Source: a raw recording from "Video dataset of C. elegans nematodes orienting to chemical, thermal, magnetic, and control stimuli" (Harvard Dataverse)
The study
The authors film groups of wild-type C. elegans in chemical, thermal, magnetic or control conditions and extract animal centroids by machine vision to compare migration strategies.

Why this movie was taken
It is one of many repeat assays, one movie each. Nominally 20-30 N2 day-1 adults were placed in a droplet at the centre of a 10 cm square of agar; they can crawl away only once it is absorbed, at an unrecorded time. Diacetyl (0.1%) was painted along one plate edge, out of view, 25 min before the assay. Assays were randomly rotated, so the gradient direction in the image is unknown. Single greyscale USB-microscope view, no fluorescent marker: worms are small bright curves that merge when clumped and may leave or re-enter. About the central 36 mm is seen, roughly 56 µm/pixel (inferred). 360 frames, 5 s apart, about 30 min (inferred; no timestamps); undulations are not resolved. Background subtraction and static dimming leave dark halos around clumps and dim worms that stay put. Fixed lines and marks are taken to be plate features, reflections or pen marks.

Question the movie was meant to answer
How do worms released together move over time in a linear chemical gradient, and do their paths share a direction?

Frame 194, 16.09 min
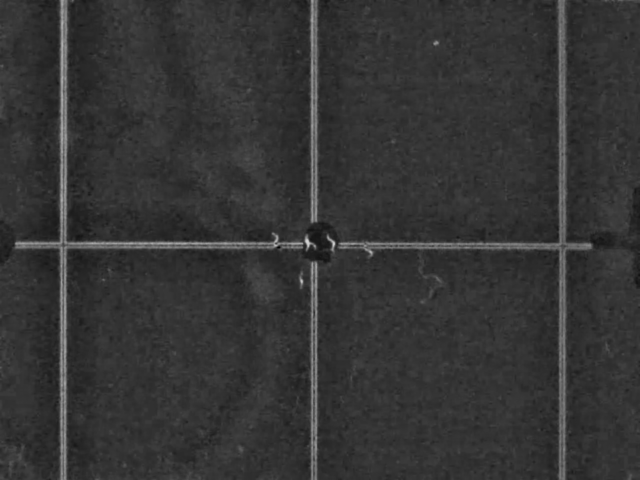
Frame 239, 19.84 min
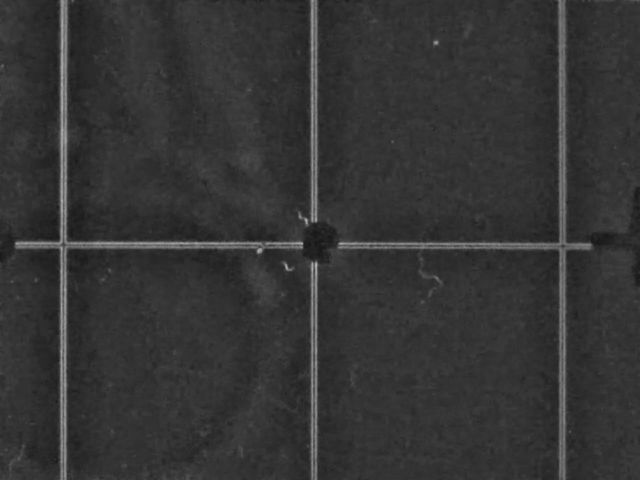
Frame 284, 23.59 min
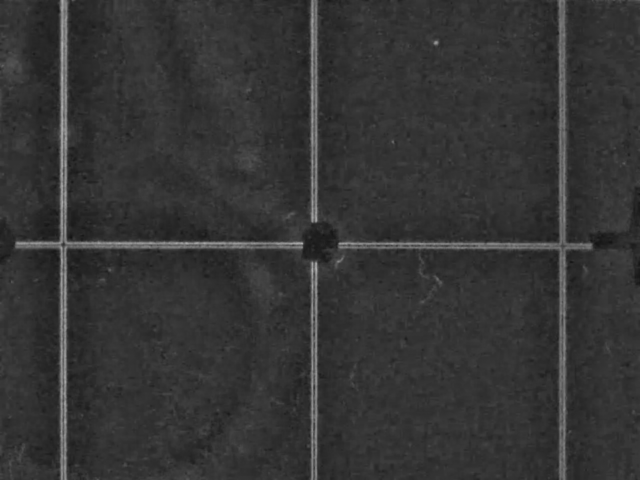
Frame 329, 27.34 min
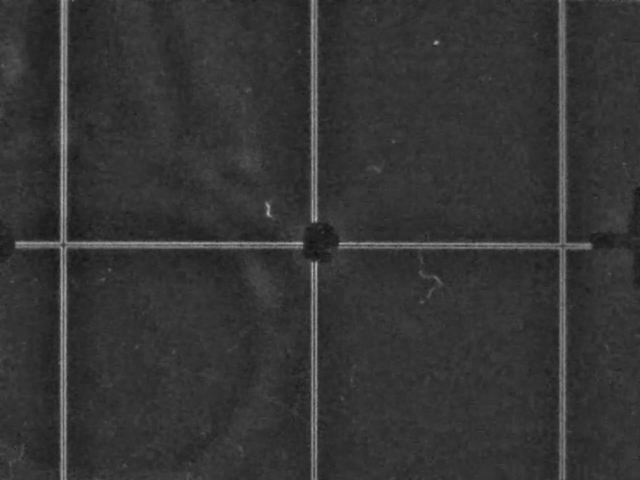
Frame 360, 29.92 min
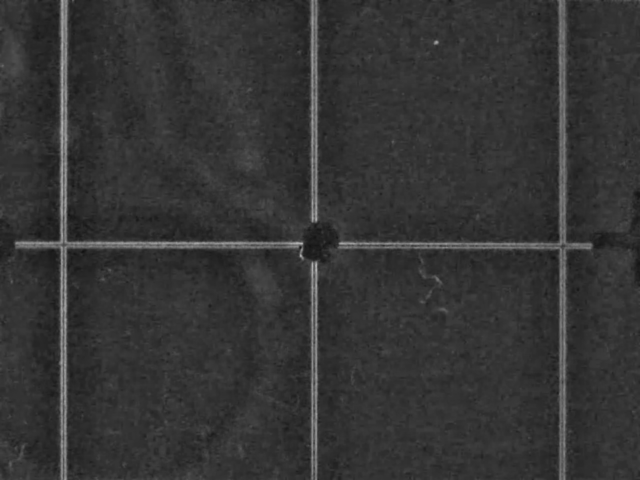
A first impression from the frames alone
Late searchers loiter on the side of the release point opposite the group's migration. Seen: from about 17 min, the one to three worms still near the release point lie mostly on the sparse-side flank. This holds in the sheets at 17.92, 19.59, 19.84, 20.50, 22.17, 24.75, 25.59, 26.42, 27.34 and 29.92 min. The few clear exceptions include single bodies at 18.75, 23.59 and 28.17 min. The notes mention flank switching but not this one-sidedness. Simple drift up an odour gradient, added to attraction to the release point, should shift searchers the other way. Inference: (a) an escape filter, in which worms straying to the favoured side stop turning and leave while those straying the other way turn back and stay visible; (b) the stayers are adapted to, or averse to, diacetyl; (c) the retaining chemical trace lies off-centre. Caution: very few animals, so the positions are strongly correlated, and worms on the favoured side often look fainter and may be missed.

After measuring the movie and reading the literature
Late worms' one-sided loitering is weak, local offset
In one assay the few worms still circling the release spot after 17 minutes spent somewhat more time on the side away from the crowd's heading, but the shift is about half a millimetre, comes mostly from about three worms over three minutes, and did not recur in any of five other assays.

Two needed tests are missing: a mean per identified animal, because tracks break at the halo and crossings, and the true odour direction and droplet edge, which were not recorded. The favoured side is inferred from where worms went, 12 degrees above right.

Seen: in 1 movie, worms within 4 mm of the release point after 17 min were detected 165 times on the side away from the crowd's heading and 102 times towards it, a mean shift of 8.4 px or 0.5 mm (interval 2.9-15.5). Most comes from frames 206-240, with about three worms (72:32). Later it is 93:70, and the last 40 frames lean right, 18:24. Dimness on the right does not explain it: synthetic worms are recovered equally on both sides.

It recurs in 0 of 5 other movies. Residents lay on the favoured side or at zero in 3 of 3 diacetyl assays (+19, +25, 0 px) and on the heading side in 2 of 2 controls (+11, +6), though several of these still held clumps and two headings are weak or unstable. All six near-field clouds are off the halo centre by 6-35 px, and in 5 of 6 the direction persists from frames 101-205.

Could processing or excerpting produce it? The halo made by background subtraction sets the reference point: moving it 0.6 mm erases the bias, and recentring on frames 101-205 leaves -3.6 px, interval -10.1 to +1.2. That recentring is partly circular if the bias was already acting. The sampled stills made the bias look steadier than it is. Pixel and blob measures disagree in CTX7 (0 against +13.6).

Untested: cause. Odour-blind homing to a slightly displaced patch reproduces the shift (-6.3 or -13.3 px for 6 or 12 px). An escape filter alone puts the remnant on the favoured side. Against my reading, stayers that are all averse would also reproduce it (-9.3 px, 64% left), and frames 206-240 exceed the earlier offset. Three departures went right and two left excursions came back, as a filter predicts, but two worms came back from the right or upper right. Chance alone gives such a shift in 6-10% of simulated runs.

I conclude, for this movie only, that correlated search by a few animals around a slightly off-centre patch is most likely (65%), with no demonstrated link to diacetyl. The nearest opened paper, PMC4358340, describes local search near a starting area; what remains new is an unestablished half-millimetre shift. The preprint was not found and the record does not mention it.

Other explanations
(1) Averse or adapted remnant (about 10%). For: a simulation with all stayers averse and bias 0.6 gives -9.3 px and 64% left, as seen, so it is not excluded. Against: needs nearly all stayers averse (30% averse gives +3.2 px); last 40 frames lean right (18:24); 0 of 3 other diacetyl movies. Sensory state cannot be seen.
(2) Escape filter without averse animals (about 6%). For: three departures went right (starts f217, f249, about f296), two left excursions (f297-306, f332-344) returned. Against: a worm also returned from up and right (f317-326) and another from the far right (f302-346); identities are lost at crossings; well-populated simulations put the remnant on the favoured side or near zero (+4.0 to +13.5 px with bias on).
(3) Chance with a centred patch (about 16%): 5.8-9.5% of simulated runs reach this shift, and the side was singled out after seeing the frames.
(4) Missed faint right-side worms (about 3%): recall equal on both sides.

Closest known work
Nearest opened: PMC4358340 (passages): worms removed from food search near the start with many sharp turns for about 15 min, then search globally. Same: circling near a start area. Differs: no odour gradient, no side bias in the passages read. Left as new: only a 0.5 mm one-sided shift in one movie, which is not established as behaviour.
PMC5662291 (opened passages): biased random search in thermal and salt gradients with small drift. Differs: not diacetyl, no opposite-side remnant in the passages read.
PMC3818405 (opened passages): directed motion without stimuli and without shared heading. Differs: no release-spot residence.
PMC10680870 (opened, only abstract available): biased random walk and weathervaning in butanone navigation, changed by training. Differs: trained worms.
Not opened, abstract text only: PMC13419714 and PMC7874617 (avoidance of high diacetyl), PMC3254649 (indole ascarosides attract and aggregate worms).

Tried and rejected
Missed faint worms: rejected by injection and thresholds. Identical frames: none. First script failed on an import. Escape-filter simulations gave the wrong sign, but they are unfitted and many weak-homing runs had too few survivors to read. Per-animal means, the test the reader asked for, could not be made: tracks break at the halo, grid lines and crossings. Minute-bin test in main t = -2.77, treating minutes as independent; similar size with opposite sign in CTX7 (2.34) and CTRL9 (2.22), so such t values arise in a control too.

